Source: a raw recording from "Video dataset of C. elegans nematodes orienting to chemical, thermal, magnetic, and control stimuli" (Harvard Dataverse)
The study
The authors film groups of wild-type C. elegans and track their centroids to compare how they migrate in chemical, thermal or magnetic stimuli and in controls.

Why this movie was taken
It is one of many repeat assays, one movie per assay, and was not chosen for what it shows. Nominally 20-30 day-1 adult N2 worms are placed together in a droplet at the centre of a 10 cm square of agar; they can crawl away only once it is absorbed, at an unrecorded time. Coils apply a 0.65 gauss field; its onset and direction in the image are unknown. Single greyscale USB-microscope view, no fluorescent marker: worms are small bright curves that merge when clumped and may leave or re-enter the view. About 36 mm is seen, roughly 56 µm/pixel (inferred). 360 frames, 5 s apart, about 30 min (inferred; no timestamps). Body undulations are not resolved. Background subtraction dims worms that stay put for nearly the whole movie and leaves dark halos around clumps. Fixed arcs, dark spots or crosses are taken to be plate features, reflections or pen marks of unknown meaning.

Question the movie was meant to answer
How do the worms' positions change over the recording, and is there any common direction of travel in the image?

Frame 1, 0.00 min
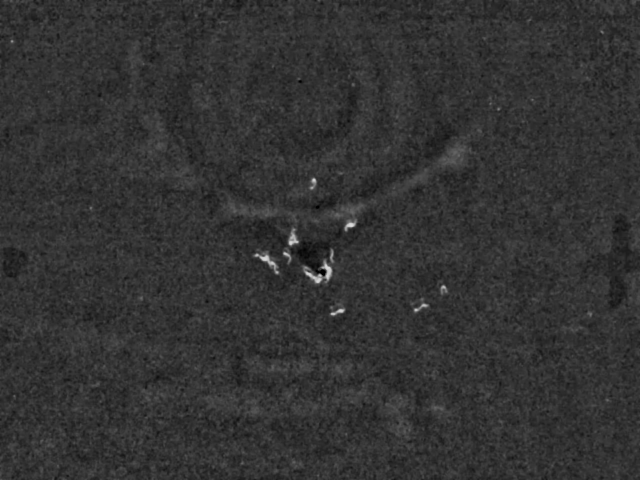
The system is a small group of day-1 adult hermaphrodite C. elegans, each about 1 mm long, crawling on agar. Body-wall muscles, driven by motor neurons, pass dorsoventral bends along each body. In other work, sensory neurons bias the switch between forward runs and reversals or sharp turns, and worms off food search locally with frequent turns before dispersing in longer runs. A magnetic sense has been proposed to act through the AFD neurons, which are also thermosensory, but that claim is disputed. This assay asks whether a 0.65 gauss field gives freely moving worms a shared heading. With field direction unknown here, only a common direction of travel in the image can be judged.

At the start, the group is partly dispersed. Several worms still touch or overlap in a clump at the probable droplet site, too merged to count, while others lie singly or in small groups around it. The farthest are roughly 7 mm away, so at least some are probably already free of the liquid, although placement could have scattered them. The separate worms hold curved or S-shaped postures consistent with crawling. They lie on several sides of the clump, and a single frame cannot reveal heading, so no common direction is established yet.

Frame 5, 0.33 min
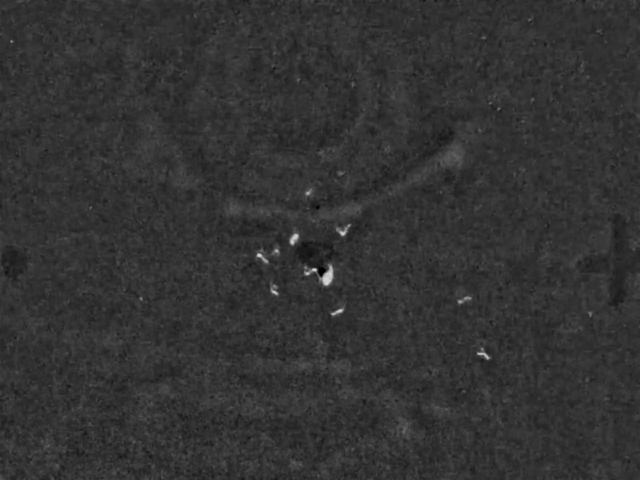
The freest worms are already making sustained runs, while those at the probable droplet site stay crowded together. The outermost worm covers about 5 mm of path in 20 s (roughly 0.27 mm/s, brisk forward crawling), but its track bends from outward through about a right angle. Its neighbour first shifts back slightly, then runs outward on a different heading; this is probably a brief reversal or turn, the pattern by which the premotor circuit reorients a worm between runs.

At the probable droplet site, the loose ring of worms gathers into one compact mass. Residual liquid may be drawing bodies together by surface tension; N2 worms usually aggregate little, so social clumping is less likely. One worm appears to break from the small group beside it and travel about 1.5 mm in the last 5 s, whereas the worm just beyond the clump on the near side of the two runners barely moves. With individuals heading differently and changing course, no common direction is evident.

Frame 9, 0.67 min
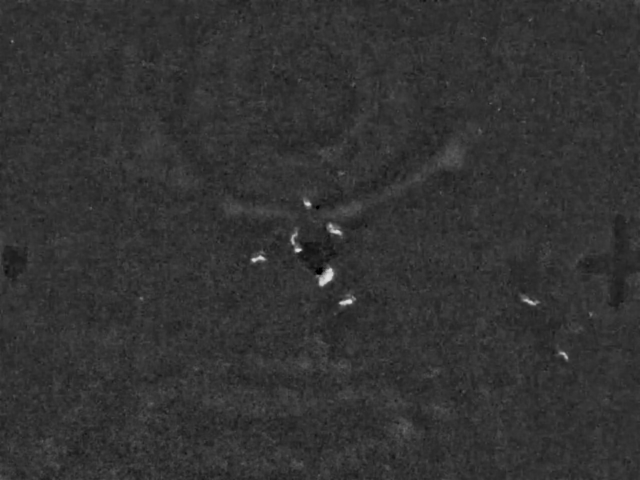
The movers now briefly share a heading, although much of the group hardly travels. The outermost worm pauses for about 5 s, then runs roughly 4.5 mm in 15 s (about 0.3 mm/s) toward the side with the cross mark. Its neighbour goes the same way but slows from about 0.3 to 0.1 mm/s, so forward drive is being adjusted separately in each animal.

Two worms from the far side of the clump also head that way. One passes beside the clump, covering about 4 mm, and meets the worm that had barely moved; their outlines merge. The other crawls to the clump and disappears into it. Crawling therefore helps feed the clump, so surface tension need not have gathered it alone, though residual liquid could hold arrivals.

The remaining separate worms shift only about 0.5 mm or less, in differing directions. Four similar headings for under 20 s, two of them inward, could be chance; a magnetic response cannot be inferred.

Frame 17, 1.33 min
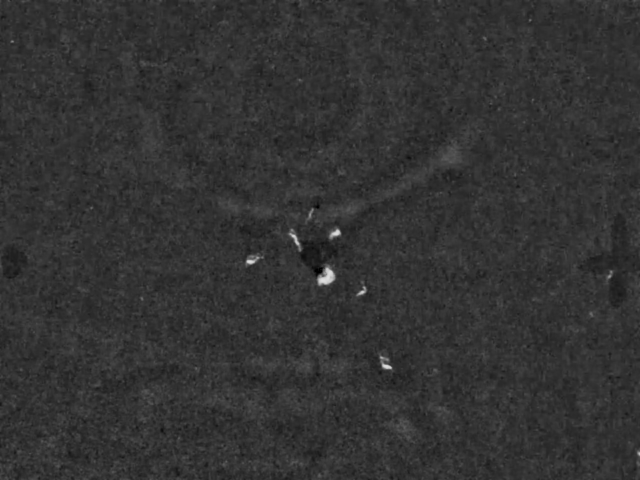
The most mobile worms keep running while the clump gains another member. The two merged beyond the clump separate: one runs about 3 mm outward in the next 10-15 s (nearly 0.3 mm/s) and then slows slightly, while the other shifts only about 0.5 mm. Their contact was therefore temporary, unlike the retention seen at the droplet site. There, a worm from the far side crawls across and is lost into the clump, and none is seen to leave. Residual liquid, or repeated body contact that interrupts forward runs, could be holding them; these images cannot separate the two.

Of the two distant runners, one reaches the edge of view and turns along it, and the other bends away near the cross, probably through ordinary steering or reorientation between runs. The other separate worms mainly change posture in place. The brief shared heading thus breaks up. Most long runs still lie on the cross side, but with so few movers this does not establish a common direction.

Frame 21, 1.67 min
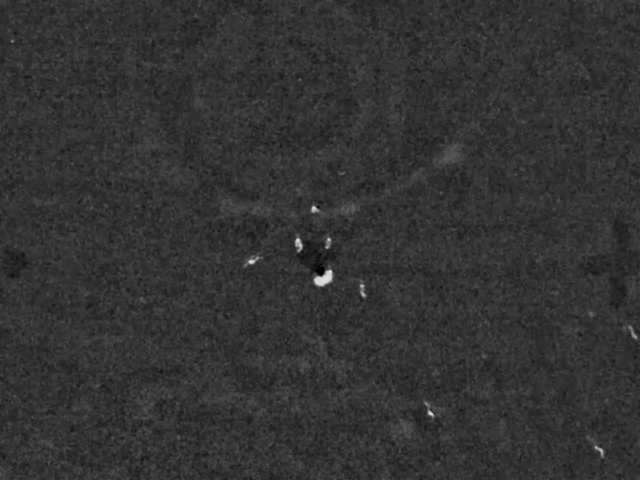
The worms divide further between a few in long runs and most in local turning near the droplet site. The runner farthest beyond the clump keeps going outward, about 3.5 mm in 20 s, but slows and curves as it goes. The worm at the cross shifts inward about 0.6 mm, then heads outward on a new course at up to 0.3 mm/s; this fits a short reversal and reorientation, though head and tail cannot be told apart. A worm re-enters past a neighbouring edge heading inward, probably the one that had been following the boundary.

Beside the clump, a touching pair separates. One partner crawls about 2 mm in 10 s into the clump and is lost there, more evidence that the clump grows by active arrival. The other stays near the site and, like the worm opposite, becomes a compact loop, probably by deep bending, although overlapping bodies could look similar.

With outward, inward and clump-bound travel together, no common direction emerges.

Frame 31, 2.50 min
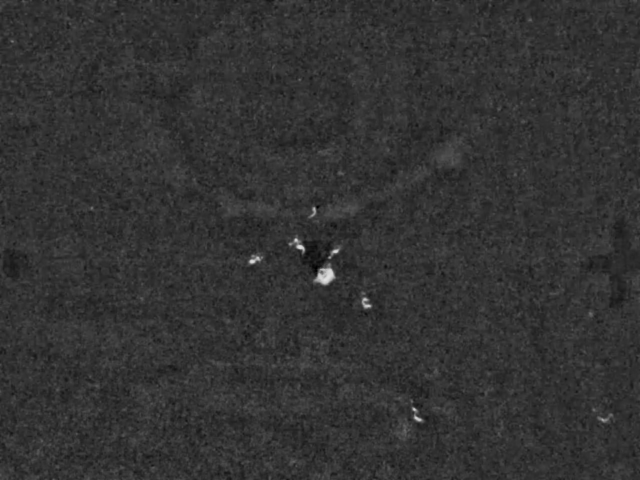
The long runs have given way to local reorientation, so the worms still in view move a lot but travel little. The runner beyond the clump continues outward about 1 mm, then doubles back and shuttles within roughly 2 mm, ending close to where it began; its path is approximate because it twice becomes faint. The worm that had re-entered crawls inward about 2.5 mm, then turns back outward, while the worm near the cross leaves the view. Such course changes fit bouts of reversals and turns, as in local search off food, but reversal and forward turning cannot be separated here.

No worm is seen to join or leave the clump, yet its outline lobes, contracts and briefly opens a gap, so its members are still bending while held together. The flanking loops repeatedly open and close, supporting deep bending, although the one that ends in two parts could be two worms. The worm beside the clump drifts about 0.7 mm away, then curls. No common direction emerges.

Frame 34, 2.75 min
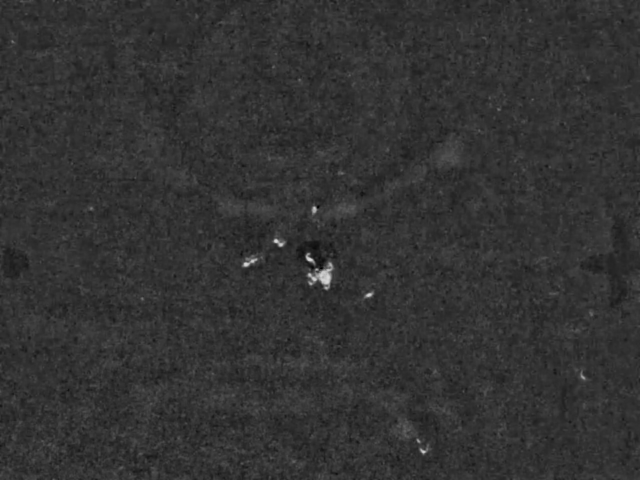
The worms held at the droplet site are loosening even as a neighbour joins them. Most of the change comes in the last 5 s: bodies bend out from the far flank of the clump and a lobe protrudes at its base. Either the members' bending is overcoming whatever held them, or this is another temporary opening; none has clearly left. The worm flanking the clump straightens, closes the gap and merges with its upper edge, so recruitment by crawling continues.

The loop opposite parts into two bodies, confirming that it was two worms. One shifts away from the clump by nearly 1 mm, while its partner crawls about 1 mm toward it.

Farther out, longer travel resumes. The shuttling runner moves nearly 2 mm outward, while the worm near the view's edge turns back inward and reaches about 0.3 mm/s toward the cross. Their headings are nearly opposed, and the worm nearest the clump on that side mainly uncurls in place. No common direction emerges.

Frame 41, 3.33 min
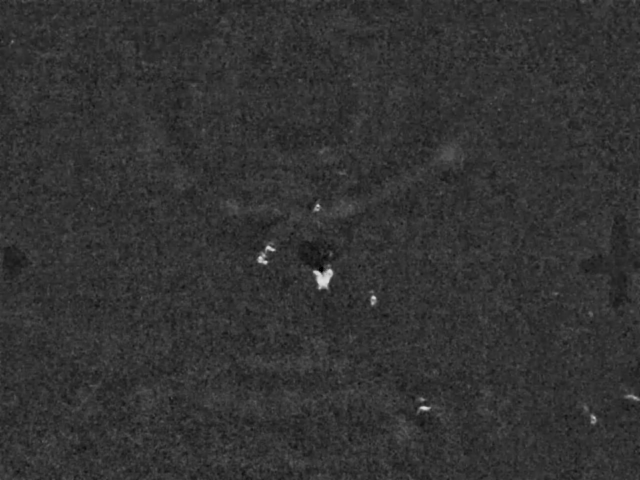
The worms held at the droplet site draw back together, so the loosening was another temporary opening and not an escape. The inner worm of the pair that had just parted opposite crawls into the clump's upper edge within about 10 s. The members then sprawl sideways before packing, by about 3.17 min, into a compact V-shaped mass, with none seen to leave. Their muscles are still bending them, but whatever retains them, residual liquid or mutual contact, still wins.

The outer worm of that pair crawls toward the long-standing outermost worm on the same side, closing from about 2 mm to under 1 mm. The other nearby worms mostly bend in place.

Farther out, reorientation keeps alternating with runs. The shuttling runner wavers for about 15 s, then curves inward along roughly 4 mm of path in 20 s (about 0.2 mm/s). The worm that had headed toward the cross hesitates, moves back outward, then runs away from the cross at about 0.3 mm/s. Another worm appears at the view's edge, possibly an earlier leaver returning. These near-opposite runs show no common direction.

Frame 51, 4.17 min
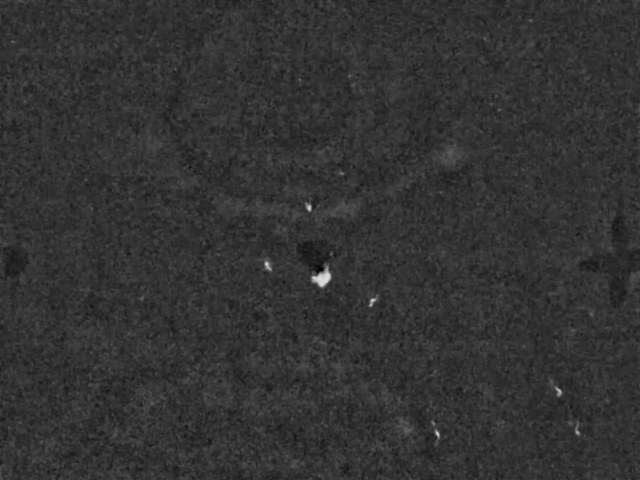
The clump gains another member by active crawling, while the far runners loop instead of dispersing. One of the two worms opposite reaches the clump's edge within about 15 s, covering nearly 2 mm, and merges into it by 3.75 min. Its partner stays tightly bent and drifts less than 0.5 mm. Clump members still push out short lobes, the latest a thin extension on the upper flank, but none leaves: body bending continues without net escape. The other nearby worms mostly change posture in place.

Farther out, a worm runs about 3.4 mm away from the cross in 15 s, then swings round and comes back at up to roughly 0.25 mm/s. Its broad turn suggests sustained steering, although a reversal between frames could be hidden. The two worms near the edge converge to about 1.4 mm and separate again, too ambiguously to tell which is which. All three far movers share one sector, but their looping, changing courses give no common heading.

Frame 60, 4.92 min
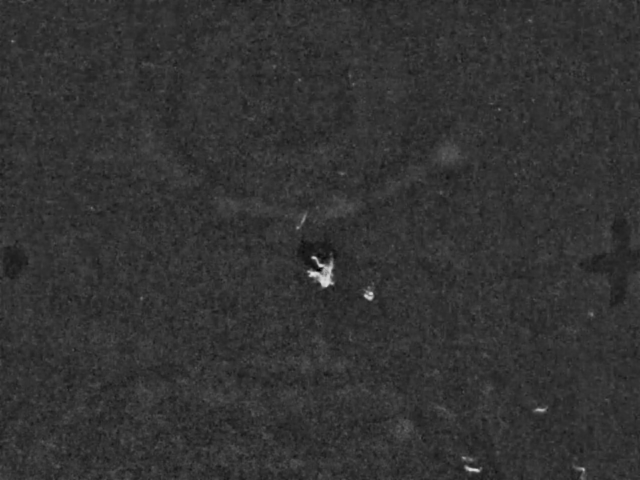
The last worm on the far side of the clump ends its local turning and runs in, so the clump gains a neighbour through active crawling. That worm bends in place until about 4.5 min, covers roughly 2 mm in the 10 s to 4.83 min, and now touches the clump's upper edge. Clump members push out a flank lobe that nearly parts at 4.42 min, then draw back together; by now several bodies splay outward. Their bending repeatedly opens the group, but none has left, so residual liquid or mutual contact may still retain them.

The worm above drifts about 0.7 mm toward the clump as it straightens, while the one on the cross side coils tightly in place.

Farther out, one runner goes about 2.4 mm inward, then heads back at nearly 0.2 mm/s along almost the same path. This fits a reversal, though a sharp turn could be hidden between frames. The two edge worms, whose identities are uncertain after they pass close together, finish on diverging courses: one inward, one outward. No common direction emerges.

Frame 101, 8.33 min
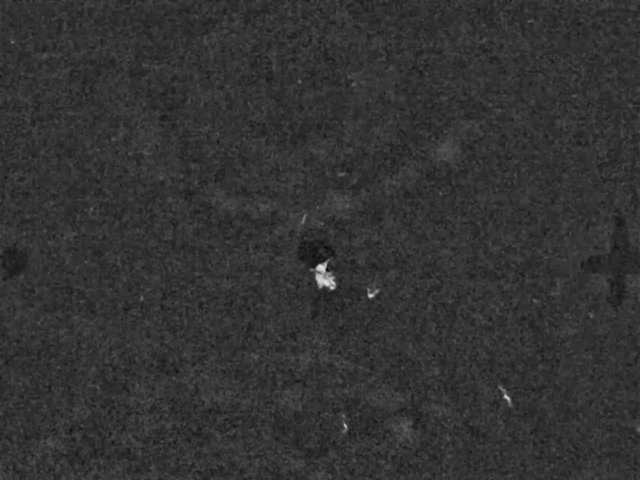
Clump members can now separate, but their freedom is brief. One extends from the upper flank by 5.50 min and lies free by about 5.8 min. At 6.08 min this worm, tightly curled, is about 0.5 mm clear of the clump, and another body on the opposite flank is nearly or fully apart. By 6.67 min both have apparently rejoined; the group then stays together, although bodies briefly splay from several sides near 8.0 min. Continuous adhesion therefore cannot hold every member. Frequent turning and renewed contact probably help return them, although a residual wet patch could still confine them.

The cross-side neighbour uncurls, shifts under 1 mm toward the clump, then returns and coils again: active bending with little net travel. The worm above the clump, which curled, straightened and crawled until about 4.7 min, now keeps its place and slant. It may have become quiescent or stuck.

Far movers make inward excursions, one coming within about 5.5 mm of the clump at 6.50 min, before worms again appear farther out. Their identities are uncertain. By 8.33 min three are spread across different parts of their former sector, so repeated reorientation still yields no common direction.

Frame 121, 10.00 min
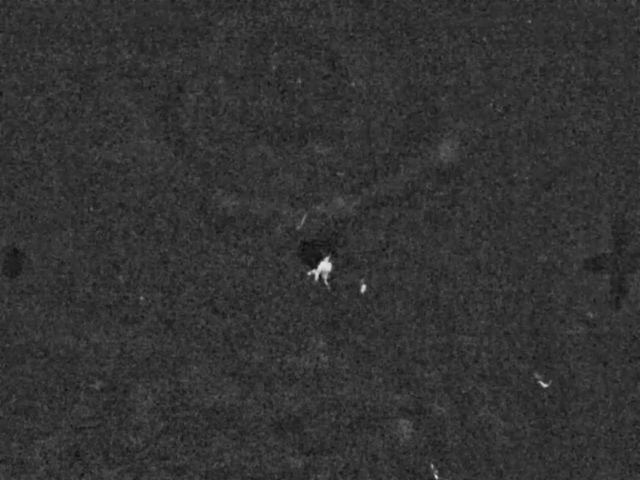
Clump members keep bending hard but still do not disperse, while far worms reorient and cross the view's boundary. The group goes from two lobes to an open ring at 9.42 min, then to a smaller packed mass with bodies splayed like legs. None is seen to leave, so the smaller outline probably reflects overlap. The cross-side neighbour uncurls, shifts about 0.6 mm toward the clump and coils again, so strong local bending also occurs outside it. The slanted worm above stays almost still, changing only slightly at its lower end, so the worms near the site range from vigorous bending to near-quiescence.

Farther out, one worm stalls, curls at 9.42 min, then runs outward roughly 3 mm in 20 s; this fits a deep omega-type turn between runs. Another enters below the cross, hesitates, then crawls inward at nearly 0.2 mm/s. A third probably exits just after 8.67 min.

All three drift partly away from the cross side, but two go outward and one enters from that side. With so few worms and earlier opposite runs, this is not a common heading.

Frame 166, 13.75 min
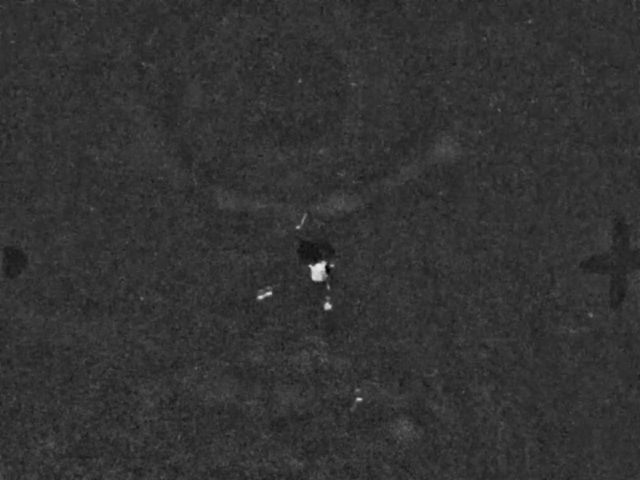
The clump now loses a member by active crawling, the clearest escape so far. Its bodies loosen by 11.83 min, one extends from the flank away from the cross over the next half minute, and it lies free by about 12.6 min. By 13.17 min that animal is about 2.5 mm from the clump's centre, and by 13.75 min about 3.4 mm. This slow net progress suggests turning or pauses, but passing beyond earlier brief separations argues against firm trapping. The rest pack together again, so contact or a residual wet patch may still slow their dispersal.

The cross-side neighbour ends its coiling, uncurls and crawls round below the clump, about 2 mm from its start, then curls again without joining.

Farther out, one worm loops and then leaves on the cross side by about 12.6 min. Another enters from the lower edge, crawls inward, then wanders back and forth over about 5 mm, consistent with local search. The clump leaver and the exiting worm head roughly opposite ways, so there is no common direction.

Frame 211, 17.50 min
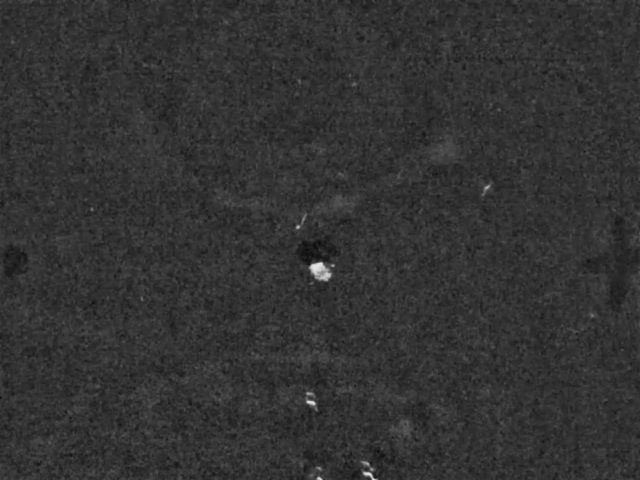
The clump is now exchanging members with the agar, taking in one neighbour and releasing another into a long run. The curled worm below it uncurls by 14.33 min and merges by 15.00 min. At 15.83-16.00 min a thin body stretches from the clump's upper side, and by 16.08 min a worm lies free there; it may even be the recent arrival. From 16.25 min it covers about 7.7 mm in 35 s (roughly 0.22 mm/s) on the cross side, reaches nearly 13 mm from the clump, then bends back and ends about 10 mm out. Such a sustained run argues against firm trapping, though the rest keep bending and packing together.

The earlier leaver first drifts slowly outward, then from about 15.3 min breaks into a run of roughly 0.25 mm/s, reaches the lower edge near 16.2 min, turns along it and heads back inward. It meets another mover near 17.0 min, after which the two cannot be told apart. Up to three worms then cross or linger near the lower edge.

Lone, widely spaced movers show doubled outlines, probably reflections, so such an outline need not mean two worms. Travel in separate sectors, inward and outward, gives no common direction.

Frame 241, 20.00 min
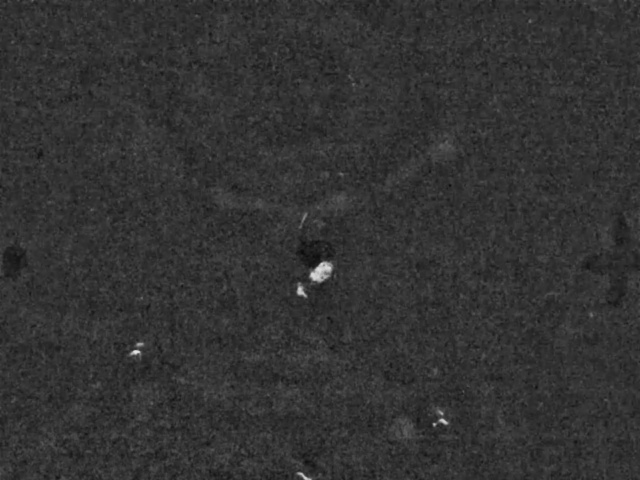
Visiting the droplet site does not always mean staying there. A worm from near the lower edge loops inward along about 16 mm of path at up to nearly 0.3 mm/s, apparently the same animal throughout, and touches the clump's underside by 19.17 min. Within 10 s a worm leaves that underside farther round in the same direction, and by 19.59 min it lies about 2 mm below the clump; by 20.00 min it has turned back to within about 1.5 mm. The matching course and speed suggest the visitor brushed past, although a swap with a member during contact cannot be excluded. This weakens firm trapping and suggests that frequent turning near contact keeps worms local. The remaining members bend and repack without dispersing.

The cross-side runner stops moving outward and swings around the group in successive runs, ending about as far from it as it began. Another worm runs about 6 mm away from the cross side in 25 s, then turns repeatedly before drifting farther that way; a third lingers at the lower edge. Inward, circling and outward travel coexist, so no common direction emerges.

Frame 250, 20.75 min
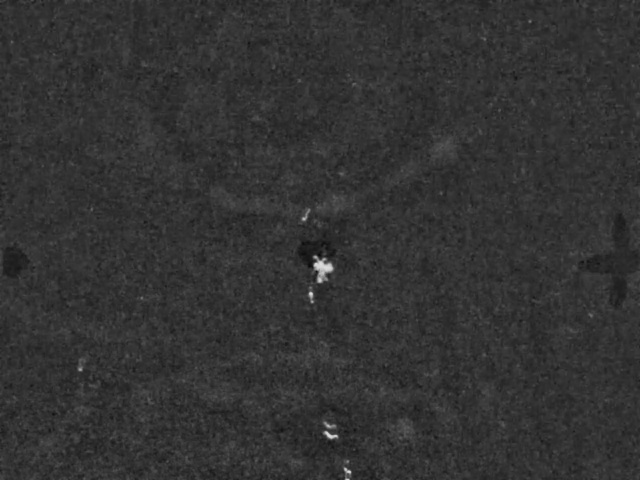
Clump members begin another bout of bending outward without dispersing, while the far worms keep mixing runs with turns. The group is compact until about 20.34 min; bodies then extend from its upper flank, and by 20.75 min it is splayed on several sides. None is seen to leave. The worm below neither rejoins nor runs off: it shifts about 0.6 mm and straightens, so staying local does not require continuous contact.

The slanted worm above ends a long near-still spell: from about 20.3 min it shifts roughly 0.3 mm along its own length and draws its lower end into a short hook. Its muscles therefore still work, although it does not crawl away.

The cross-side worm runs about 6 mm away from the cross between 20.17 and 20.67 min (about 0.2 mm/s), then shifts back slightly, perhaps starting a reversal. The lower-edge worm moves about 2.4 mm the opposite way, and the worm farthest from the cross swings down, then back and outward. No common direction emerges.

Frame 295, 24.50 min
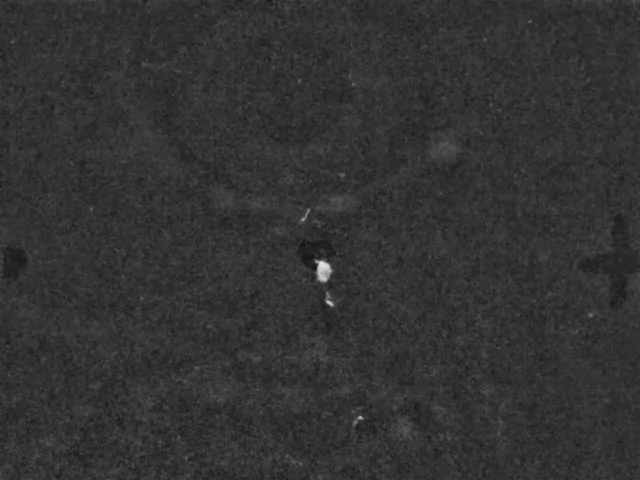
The worms near the site now trade places: one clump member comes out as a neighbour goes in. The animal below the clump first comes within about 1.4 mm of its centre, then moves off away from the cross side, reaching about 3 mm by 22.67 min before lingering and changing posture. Clump members meanwhile bend outward, with one body reaching toward it at 23.25 min and the group splaying by 23.84 min. At 24.00-24.17 min that flank body crawls out below the clump while the lingering animal is still separate; the latter then runs in and merges by about 24.4 min. By 24.50 min the clump is compact again, with the new leaver about 1.6 mm below. Such exchange fits turning and renewed contact better than firm trapping, although a wet patch could contribute.

The cross-side worm turns back toward the cross and leaves across the lower edge by about 21.2 min. The worm farthest from the cross runs along its side of the view at roughly 0.2-0.3 mm/s and exits by about 22.4 min. The third skims the lower edge for minutes, then drifts inward slowly. These routes show no common direction, but off-view travel is unmeasured. The slanted worm above keeps its place with only slight shape changes.

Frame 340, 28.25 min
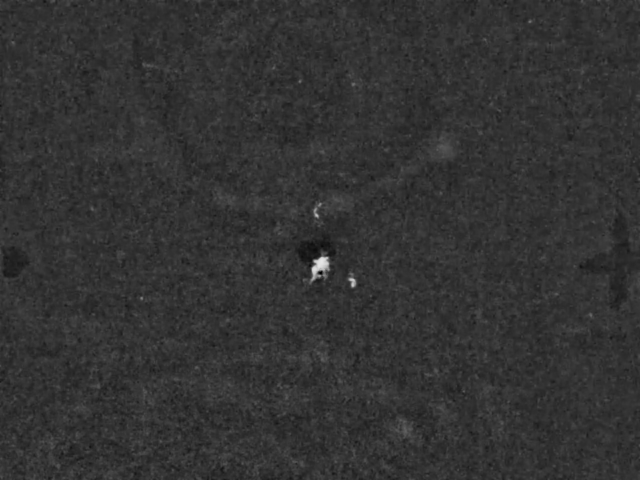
The worms near the droplet site keep exchanging contact with the agar around it: one rejoins and another leaves and loops back. The worm below the clump crawls to its cross side, turns and re-enters it by 25.00 min. The members then pack together until, from about 26.7 min, a body stretches repeatedly from the upper flank; by 27.25 min it is free. It swings out on the cross side to about 4 mm, curves round below and returns to just over 1 mm from the clump's centre by 28.1 min, about 10 mm of path at roughly 0.2 mm/s, then edges back out to about 2 mm. Sustained steering or turning soon after departure can therefore bring a leaver straight back. The clump extends bodies from its flanks and opens a gap by 28.25 min.

The slanted worm above the clump curls compactly for more than two and a half minutes, then uncurls into a bow about 0.7 mm from where it began, so it is alive and bending, though barely travelling.

The lower worm shuffles within about 3.5 mm until 27.34 min, consistent with local search, then crawls outward and leaves across the lower edge by 28.25 min. The looping return and this outward exit give no common direction.

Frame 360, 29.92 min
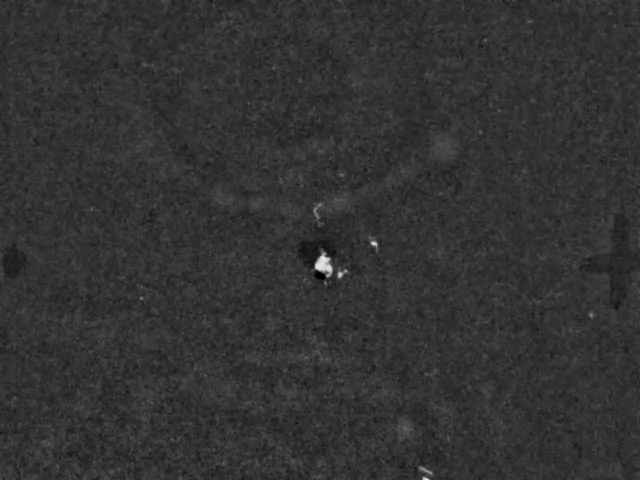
The worm that left the clump and looped back now circles the whole group instead of rejoining it. It crosses the clump's underside by 28.50 min, rounds the flank away from the cross, passes above, and is back on the cross side by about 29.4 min, at roughly 0.15 mm/s overall, slowing most above the clump. It can be followed at nearly every step, so one animal makes the loop. Sustained steering or an attractive cue at the site could keep it close; continuous contact cannot, because it is visibly clear of the clump for most of the way.

A clump member then stretches toward the cross side. By 29.92 min one worm lies a little over 1 mm from the clump's centre and another about 3 mm away, so that member probably separated while the circler moved on. The bowed worm above barely changes.

A worm, perhaps the outward searcher, repeatedly crosses in and out at the lower edge.

At the movie's end, local turning and partial exchange best describe the group. No common direction emerged in view; unknown field timing and direction, and off-view travel, leave magnetic sensitivity untested.

